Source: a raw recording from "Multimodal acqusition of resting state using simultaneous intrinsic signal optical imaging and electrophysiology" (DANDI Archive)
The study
Sensorimotor cortex of two anesthetized squirrel monkeys was recorded at rest, over 35 sessions, with optical imaging and a 32-channel linear electrode array together, so that spontaneous blood-related fluctuations can be compared with local neural activity.

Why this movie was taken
It is one session of that collection, not chosen for what it shows, and may be uneventful. Adult male monkey CS, under anesthesia, no stimulus; array inserted at a motor/premotor site. Label-free widefield imaging at 630 nm, without dye; single cells are not resolved. Left: still reference photo of surface vessels, repeated in every frame. Right: reflectance change, mid-gray for none; darker usually means more deoxygenated hemoglobin, brighter less, a slow and indirect sign of neural activity. Harsh black-and-white speckle is likely glare, the electrode or noise. Fixed contrast, -0.037% to +0.037%. The clip runs 0 to 159 s, about 1 s per frame, an excerpt (raw frames 1318-1637 of 1860), two raw frames averaged per frame, 0.7 px smoothing, on data already processed by the authors and apparently filtered to slow fluctuations. No motion correction was added. Spatial scale not recorded; orientation may be rotated or mirrored. The electrical recording is not shown.

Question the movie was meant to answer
Does reflectance of the cortical surface change spontaneously at rest, and if so where, when and with what spatial pattern?

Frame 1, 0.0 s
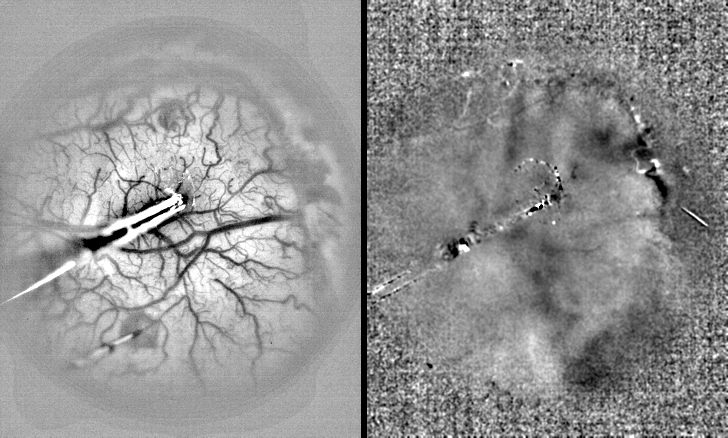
The exposed sensorimotor cortex of an anesthetized squirrel monkey is feeding neurons and glia through a branching network of pial arteries and veins, seen in the reference photo, with the electrode array entering among them. When local neurons and synapses become more active they use more oxygen, and signals from neurons, astrocytes and vessel walls dilate nearby arterioles. Over the next seconds, fresh blood usually oversupplies the tissue and washes out deoxygenated hemoglobin, the main absorber at 630 nm. With no stimulus, the experiment asks whether this balance drifts on its own, and whether it does so by cortical patch, by vessel, or everywhere at once.

At this moment the cortex is not uniform. Tissue between the electrode tip and the nearest window margin is relatively dark, as is a patch at the margin across the large vessel, suggesting more deoxygenated hemoglobin than their baseline. Paler tissue lies beside both, suggesting less. These domains are broad and soft-edged and mostly do not trace the vessel tree, so capillary-bed oxygenation probably contributes more than the large veins. Changes are only hundredths of a percent, and one frame cannot separate neural drive from vasomotion or systemic rhythms. Speckle along the array is glare, so tissue there is unreadable.

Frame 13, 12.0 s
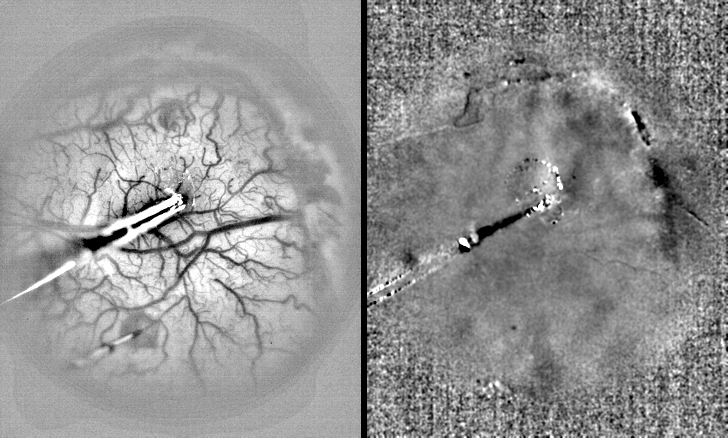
The cortex's oxygenation imbalance relaxes over about 10 s without any stimulus, so its resting blood state does drift. Across the large vessel, the deoxygenated patch at the margin fades first, halving within about 4 s and gone by about 7 s. The pale strip and its darker neighbour persist to about 8 s, and by 10 s the tissue there is nearly even. Their border stays in place while the contrast drains away, which suggests neighbouring territories returning toward baseline rather than a travelling wave. By 12 s a weak dark patch has appeared where the strip was palest, possibly the start of a reversal. The dark patch beyond the array tip weakens from about 5 s, leaving a fainter dark area in adjoining tissue by 10 to 12 s.

Slow neural fluctuation or arteriolar vasomotion could each cause this, and the filtering shapes its apparent tempo. Fine lines along surface vessels strengthen between 4 and 10 s, perhaps from changing venous oxygenation or vessel diameter, but slight brain movement could produce them too, as it could the dark margin and array.

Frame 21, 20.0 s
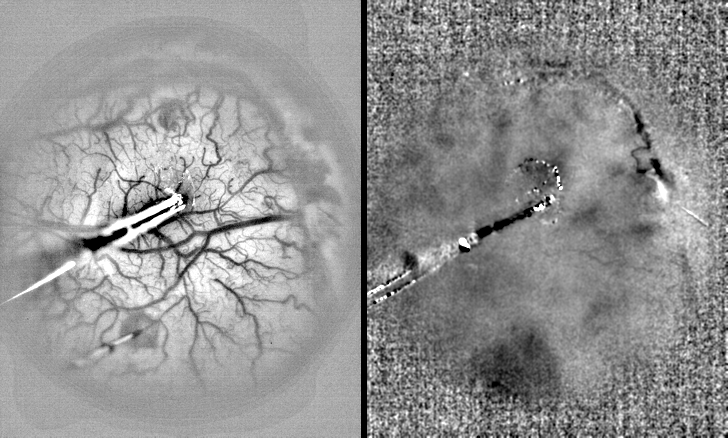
The cortex now runs local cycles of deoxygenation on different schedules. Across the large vessel, a small patch among the branching surface vessels darkens from 13 s, is strongest around 15 to 17 s, and has mostly faded by 20 s. As it fades, tissue nearer the window margin on the same side goes from several weak dark spots to one broad, darker domain at 19 to 20 s. The first patch fades in place, so this looks like separate territories out of step rather than one travelling front.

The formerly pale strip is taken into this domain: it passes through baseline near 12 s and keeps darkening to 20 s, so its reversal is full and sustained, about as rapid as the filtering allows. Beyond the array tip, a faint dark patch present at 12 s is gone by 18 s. Small dark areas also form near the outer part of the large vessel, where draining venous blood could contribute.

Such staggered timing argues against a purely uniform systemic rhythm; regional neural fluctuation or local vasomotion are both possible. A line outside the cortex flips contrast by 15 s, so slight movement probably explains the sharp changes at the margin.

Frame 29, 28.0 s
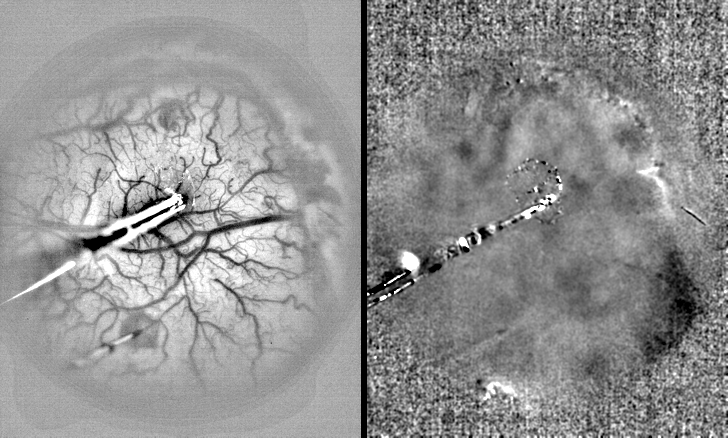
The cortex moves its strongest relative deoxygenation from one marginal territory to another without visibly passing it through the tissue between. Across the large vessel, the dark domain at the margin holds to about 23 s while a weaker darkening spreads from it toward the array. Its edge against paler tissue lies on the same line that bounded the pale strip at 4 s, now with light and dark exchanged, so this looks like a fixed boundary between two beds. The domain then fades in place and is largely gone by 27 s. A separate territory, along the window margin well past the outer end of the large vessel on the branching-vessel side, darkens from about 24 s and is strong by 27 to 28 s. Faint mottling also appears among the vessel branches between them.

This again suits out-of-phase territories, perhaps from local vasomotion or neural fluctuation. However, the new dark zone hugs the window edge and intensifies as glare at the array base and another margin changes abruptly, so slight movement or surface fluid may contribute. Fine vessel lines strengthen around 23 to 25 s, then weaken, fitting a brief venous oxygenation or diameter change, or that same movement.

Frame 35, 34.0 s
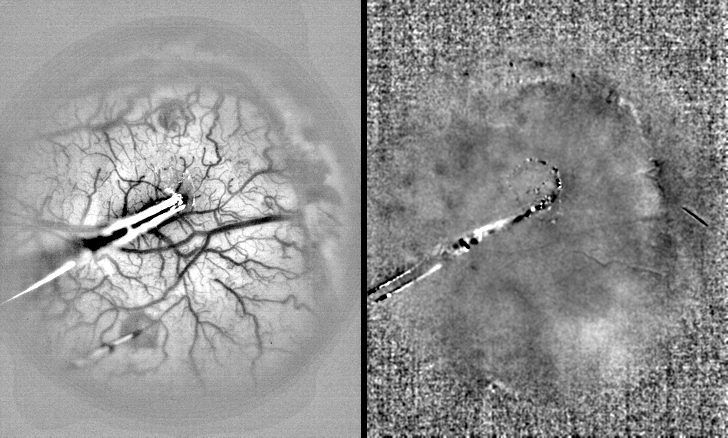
The cortex now shifts from local deoxygenation toward local oxygen oversupply. The dark territory beyond the outer large vessel peaks around 28 to 29 s and drains away in place by 33 s, while a patch among the vessel branches stays dark to about 31 s and then fades more slowly. From 32 s, tissue between that patch and the window margin brightens, becoming a broad, soft-edged pale domain by 34 s that includes a spot still weakly dark at 31 s. Fresh blood entering through dilated arterioles, washing out deoxygenated hemoglobin, would do this, whether neurons or spontaneous vasomotion drove the dilation. A rebound shaped by the filtering is also possible.

Beyond the array tip, dark curved bands around a paler area dissolve over the same seconds, so several territories relax together here, allowing some shared drive.

Glare at the array base disappears as the marginal dark zone fades, which strengthens the suspicion of movement or fluid there. The pale domain, away from that glare, is more convincing as tissue hemodynamics.

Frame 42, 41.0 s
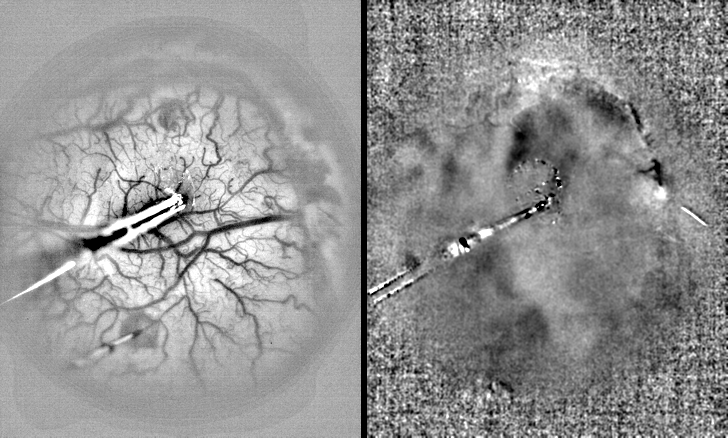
The cortex gives up its shared relaxation and splits again into neighbouring oxygen-rich and oxygen-poor territories. Across the large vessel, the pale domain near the margin is brightest around 35 s and mostly drains by 40 to 41 s, while tissue beside it darkens from 34 to 35 s, is strongest around 37 to 39 s and is easing by 41 s. This is the territory that darkened around 20 to 23 s, stopping at the same border. Between that dark tissue and the vessel branches, a pale band develops toward the array by 38 s and outlasts the original patch. This could be oversupply spreading between adjoining arteriolar beds, or a second bed dilating later. The border is fairly steep and runs beside surface branches without following one, so it may mark where two beds, or two cortical areas, meet.

Beyond the array tip, a new dark patch is distinct by 38 s and deepens to about 40 to 41 s, outlasting the other as it wanes, again out of step.

A small, very bright spot at the margin peaks around 38 to 39 s, then shrinks. It abuts a sharp dark feature while the line outside the cortex flips contrast, so movement or fluid probably contributes there.

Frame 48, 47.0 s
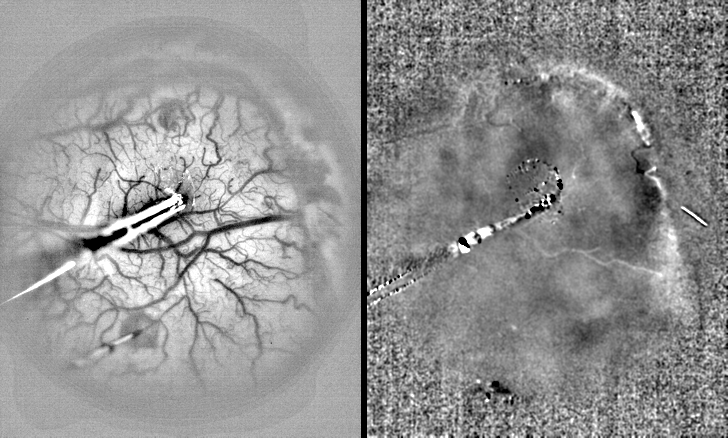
The cortex swaps its oxygen-poor territories again. Beyond the array tip, the patch that was deepening holds to about 43 s, then fades in place and is weak by 47 s. Across the large vessel, the pale band and its dark neighbour even out by about 45 s, and a modest dark patch then emerges in tissue that had been pale, consistent with oversupply giving way to relative deoxygenation.

Tissue at the outer end of the large vessel darkens from 43 to 44 s and is deepest around 46 s. It held the very bright marginal spot at 38 s and was near baseline at 24 to 29 s, when the dark zone lay much farther along the margin, so this is a different territory newly turning oxygen-poor. The bright, sharp rim beside it keeps movement or fluid in play.

A thin, winding, branched line brightens from 43 s and persists, probably a single pial vessel. The brightening is centred on the vessel with no dark partner edge, which a sideways shift would leave, so a real change is plausible: arteriolar narrowing, with less absorbing blood, or better-oxygenated blood in a venule. A change of focus remains possible.

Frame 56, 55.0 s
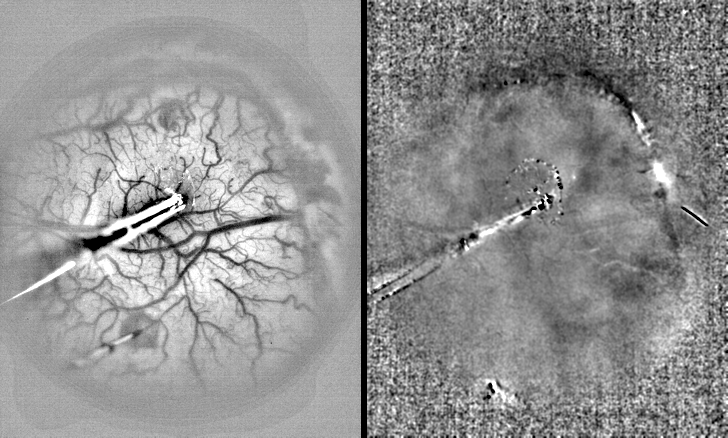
The cortex shifts its deoxygenated zone from the outer end of the large vessel to tissue on the vessel's other side. The marginal dark zone weakens after 48 s while darkness strengthens just beyond it, reaching the far side by 51 to 52 s and persisting, weaker, at 55 s. The zone's centre moves smoothly by about a quarter of the window's width between 46 and 55 s. This near-continuous shift tempers my earlier reading of territories simply fading in place: a slowly spreading vasomotor or neural change is possible, though sequential activation of neighbouring beds would look similar.

Nearby, a pale, oxygen-rich core is partly ringed by darker tissue from 48 to 52 s, then evens out by 55 s. Dilation in one arteriolar bed with reduced flow around it could produce this, but filtering might exaggerate the surround. Beyond the array tip, separate dark spots at 50 to 52 s give way to a faint band.

The pial vessel's bright line weakens by roughly half by 51 s but is still present at 55 s, although the margin and the line outside the cortex have flipped contrast by 54 s. Movement alone would be expected to reverse the vessel with them, so a lasting change in its diameter or blood oxygenation stays plausible.

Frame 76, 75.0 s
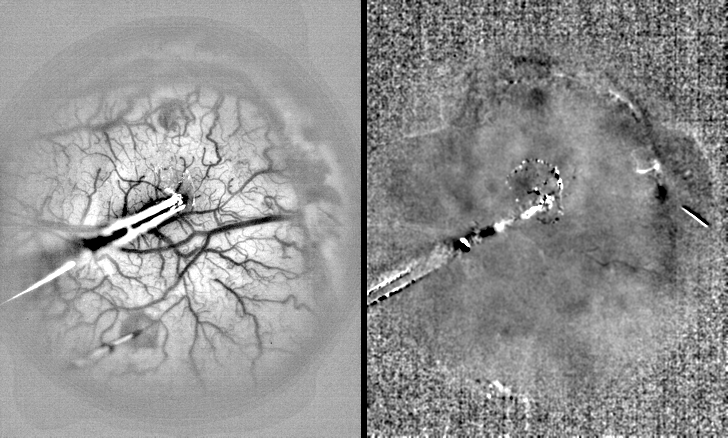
The cortex keeps passing relative deoxygenation between local territories. Across the large vessel, darkness near the branches fades by 62 s, while a domain present deeper in this tissue at 58 s later lies nearer the margin, from about 65 to 72 s, then becomes diffuse. Beside it, the marginal territory nearer the array base, dark at 20 and 38 s, is oxygen-rich from about 56 to 66 s, again on its own side of the fixed border. A second territory, between the array tip and the outer large vessel, darkens around 62 s, contracts to a compact patch by 68 s, and is replaced by paler tissue at 75 s. That decline fits fresh flow washing out deoxygenated hemoglobin, whether vasomotion or neural activity set it off.

Pial vessels across the window stand out as fine relief from 68 s, strongest at 72 s, and mostly vanish by 75 s. The margin and outside line reverse contrast too, so slight brain or camera movement is likelier than coordinated vessel dilation. The branched vessel's bright line fades by about 65 s and the vessel is dark by 72 s, but this darkening comes with the relief and so says little about its own tone or blood.

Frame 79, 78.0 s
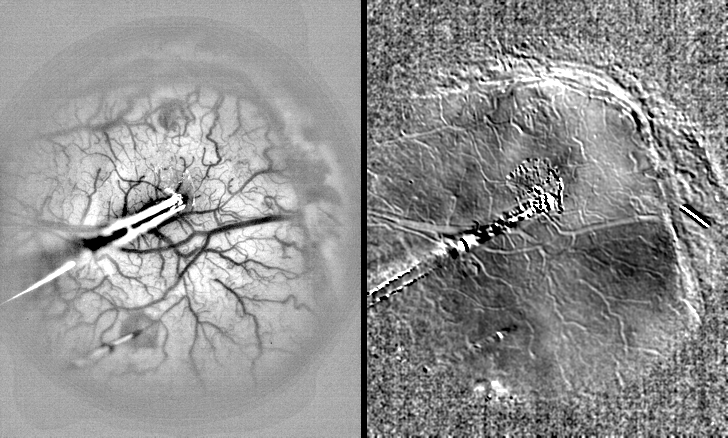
The cortex probably shifts as a whole here, while its surface darkens on average and one territory seems to turn especially oxygen-poor. From 76 s, pial vessels across the whole window stand out as fine relief, stronger at each frame to 78 s and opposite in sign to the relief at 72 s. Many carry paired light and dark edges, and the window margin and array glare change with them. Coordinated vessel narrowing or better-oxygenated venous blood could brighten vessels, but would not move the margin, so brain or camera displacement is likelier. A deep breath or blood-pressure change might cause it; the slow filtering would stretch a brief jolt over seconds. Mean reflectance of the readable tissue falls by about 0.005%, its largest swing so far, which a transient systemic deoxygenation or an illumination change could produce.

Beside the outer large vessel, on the branching-vessel side, a broad domain darkens from 76 s and deepens to 78 s, stopping steeply at the vessel while tissue opposite stays paler. Rising deoxygenated hemoglobin in one vascular territory fits, through reduced flow or greater oxygen use. But its timing matches the displacement, so a tilt of that cortical surface changing its illumination is a serious alternative.

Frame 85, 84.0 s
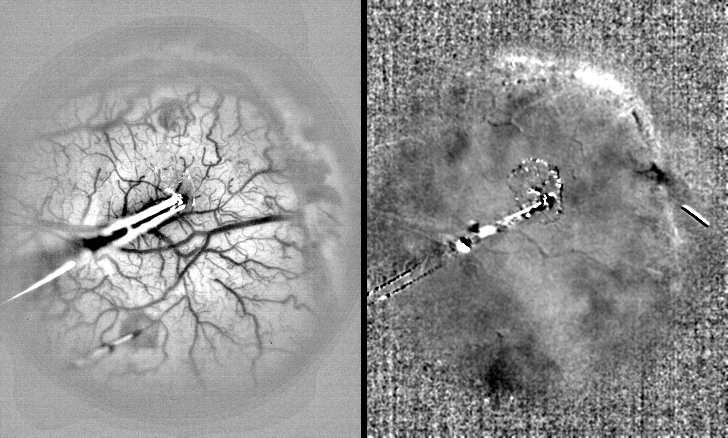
The cortex settles back into place and is left with a patchy oxygen pattern that outlasts the jolt. Vessel relief peaks around 79 s, nearly vanishes by 83 s, and at 84 s is faintly reversed. The mean darkening of the whole window follows the same course, deepest at 79 s at about 0.0055% and gone by 84 s. The dark domain beside the outer large vessel deepens to about 80 s, then breaks up and weakens on nearly the same schedule, losing its steep border at the vessel. That strengthens the tilt or illumination explanation, though a brief real deoxygenation could be mixed in.

Among the branching vessels, a broad pale band grows from about 80 s and persists at 84 s with little relief left. It crosses several surface branches, so it more plausibly reflects capillary-bed oxygen oversupply, perhaps from local arteriolar dilation. Next to it, toward the window margin, tissue darkens from 78 to 79 s and contracts to a compact patch by 84 s. The two meet along the fixed border seen at 4, 22 and 38 s, suggesting opposite phases in the same neighbouring beds. Glare adjoined that patch until about 82 s, so fluid or residual movement may contribute there.

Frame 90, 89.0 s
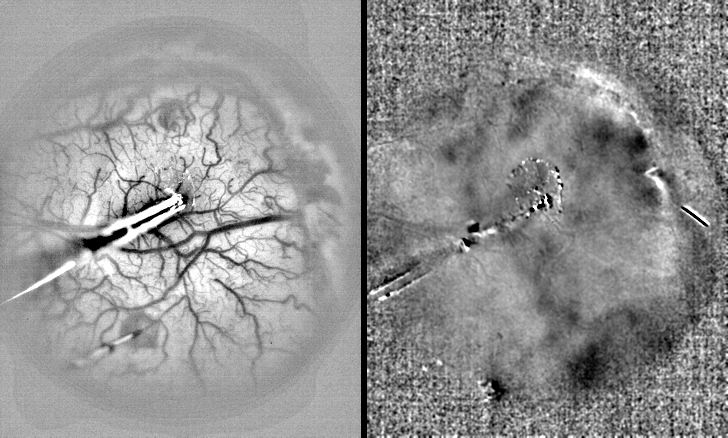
The cortex nearly inverts the pattern it showed at 80 s, turning the oversupplied tissue among the branching vessels relatively deoxygenated. The pale band weakens from 86 s, and by 88 to 89 s a dark band occupies much of its place, while the darker tissue on its other side turns pale. Vessel relief also returns at 85 to 87 s, with opposite sign and about a third of its strength at 79 s. It mirrors the relief at 72 s, 7 s before that peak. A second movement would hardly match so closely; two-sided filtering of one jolt would, since it leaves such lobes on both sides of a transient. Part of the tissue reversal is therefore probably the filter's rebound, though arteriolar tone returning after dilation would look similar.

Two changes are too large for rebound alone. A domain at the window margin darkens from 85 s and by 89 s is as dark as any tissue so far, having been only mildly pale before. Beyond the array tip, tissue darkens from 85 to 86 s, condensing into marginal patches by 89 s. Rising deoxygenated hemoglobin there is plausible, perhaps following the same bodily event, although the adjacent rim turns bright. The compact patch from 84 s shrinks into speckle, making fluid or glare likelier there.

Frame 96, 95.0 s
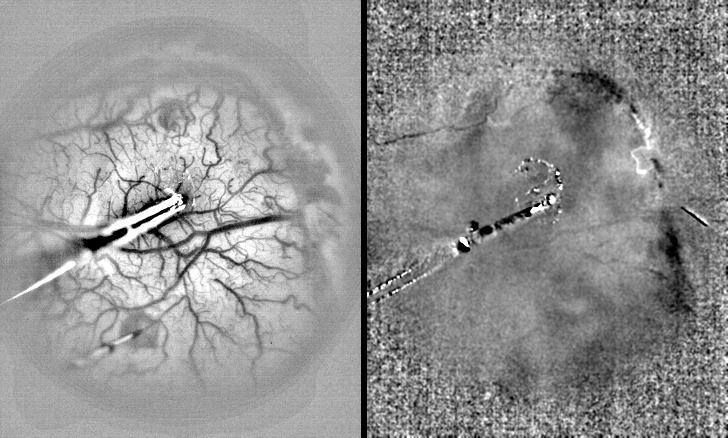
The cortex lets its deoxygenated territories recover, with tissue among the branching vessels returning toward baseline. The dark band reaching toward the array and the domain at the window margin hold until about 92 s, then fade in place. By 95 s the band is nearly gone, small pale patches lie along its former course, and the domain is only diffuse. Renewed arteriolar inflow clearing deoxygenated hemoglobin would do this, as would falling oxygen use. The whole cycle from pale to dark and back takes roughly 10 to 15 s, a tempo that suits slow vasomotion or neural fluctuation but that filtering also favours.

Beyond the array tip, the marginal dark patches weaken from 91 s while darkness grows in adjoining tissue farther along the margin. This could be a spreading or sequential change, but the neighbouring rim flips from bright to dark and a second dark rim appears by the outer large vessel, so movement or fluid is likely involved. One pial vessel emerges as a thin dark line from 92 s, perhaps from dilation or less oxygenated blood, though displacement remains possible.

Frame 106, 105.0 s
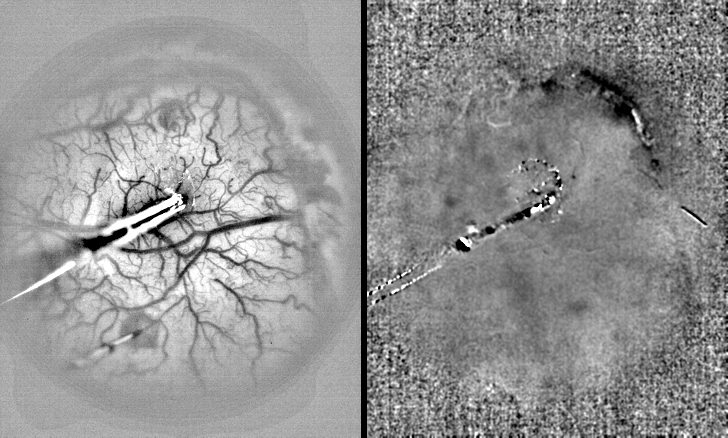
The cortex moves from patchy deoxygenation to its most even oxygen balance for some time. Among the branching vessels, a curved oxygen-poor patch forms around a paler core by 97 to 98 s, then fades in place, leaving a small weak spot and a faint band nearer the array by 105 s. The territory beyond the array tip stays dark to about 98 s and is mostly gone by 102 s, while tissue near the opposite margin turns slightly pale by 105 s. The window's mean reflectance hardly changes meanwhile, because paler tissue loses its excess as darker tissue recovers. That favours separate beds drifting back toward baseline together over one systemic rise in inflow, which would lift the whole surface.

The dark rim by the outer large vessel and the bright marginal loop vanish over the same seconds, however, so settling movement could contribute. A sharp dark rim strengthening beyond the array tip at 105 s, without matching change in deeper tissue, looks more like edge movement or fluid. The dark pial line fades too, weakening sustained dilation as its cause.

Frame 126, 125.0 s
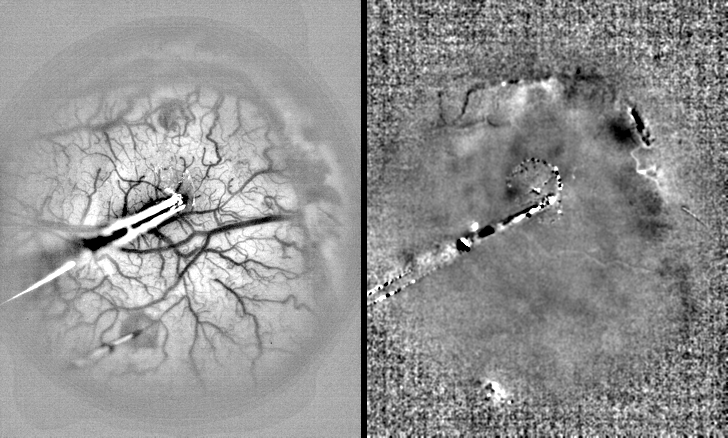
The cortex loses its even oxygen balance and swings again, most clearly near the outer large vessel. Among the branching vessels, broad, weak darkening around 108 s shifts toward the outer margin by 115 s and is diffuse by 122 s. A pale, oxygen-rich strip along the margin past the outer large vessel strengthens to about 111 to 115 s, in the territory that was dark at 28 and 96 s. Then tissue at the vessel's outer end becomes strongly deoxygenated by 122 s and weakens by 125 s, as a compact dark patch appears farther along the margin. This tissue also darkened near 46 s, so a local vasomotor or neural rhythm is possible, but two events are few and sharp glare beside it leaves movement or fluid possible.

A pial vessel running from the array tip toward the margin darkens to 112 to 115 s and fades by 122 s, while the winding branch across the large vessel that brightened at 43 s brightens again by 122 s. Neither shows an obvious opposite edge, so independent changes in diameter or blood oxygenation are plausible, probably dilation or less oxygenated blood in the first and the reverse in the second.

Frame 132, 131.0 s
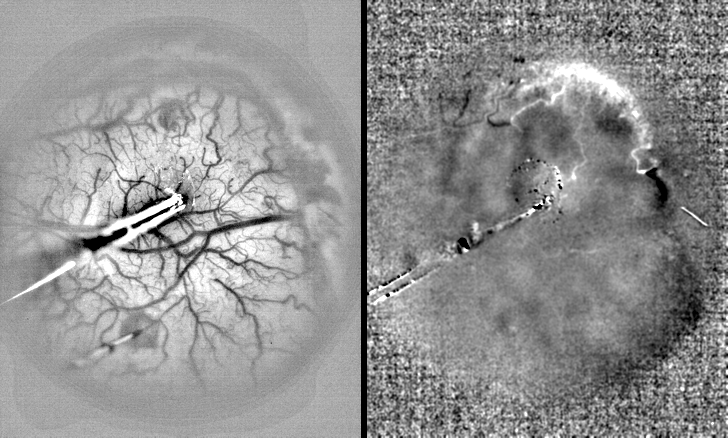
The cortex probably shifts slightly again, while oxygen balance still differs between neighbouring beds. From 128 s a bright arc builds along the margin beyond the array tip, a sharp dark rim grows nearer the large vessel, and the line outside the cortex brightens with them, so displacement or surface fluid explains these edges better than blood.

Inside that arc, the compact deoxygenated patch strengthens to about 127 s, then weakens in place, while broader tissue nearer the array tip darkens and holds. This opposite timing suits separate arteriolar beds, although the bright arc may be spilling over the first. Across the large vessel, tissue at the window margin darkens from 127 s and pale mottling appears among the vessel branches, suggesting local oversupply beside relative deoxygenation; tilt could mimic the marginal part.

A winding pial vessel near the tip brightens from 128 s, perhaps through narrowing or better-oxygenated blood, but its timing matches the displacement. Such coincidence makes the independent vessel changes I proposed at 125 s less secure.

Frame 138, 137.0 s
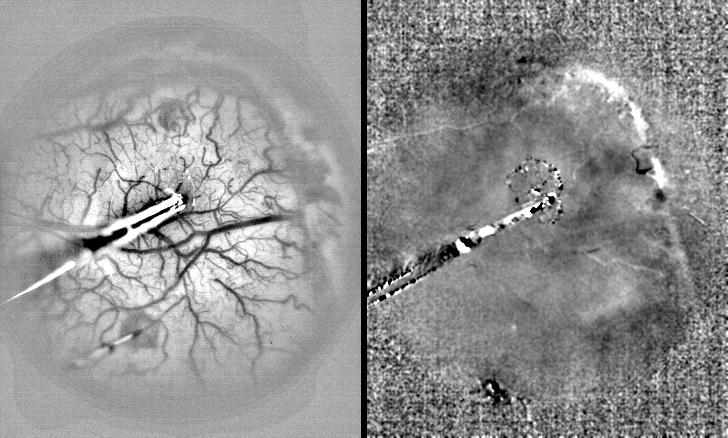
The cortex clears deoxygenated hemoglobin from its beds beyond the array tip while oxygen oversupply appears across the large vessel. The compact dark patch inside the bright arc is nearly gone by 134 to 135 s, and the broader dark tissue nearer the tip follows by 137 s. The tip tissue fades in place well away from the arc, so renewed arteriolar inflow or falling oxygen use is the likelier cause there. The compact patch is less secure: brightness reaches inward from the arc over its marginal side, which passes well above baseline by 137 s, so spillover remains possible. Between them and the outer large vessel, another bed darkens from about 134 s, again out of step.

Among the vessel branches, a pale domain forms from 133 s, is clearest around 135 to 136 s and persists, as the marginal darkness beside it weakens. Local arteriolar dilation would fit.

The marginal loop flips from bright to dark by 134 s, and the winding pial vessel fades with the line outside the cortex, which favours displacement for these sharp features. The fine branch that brightens across the large vessel by 137 s may share that cause.

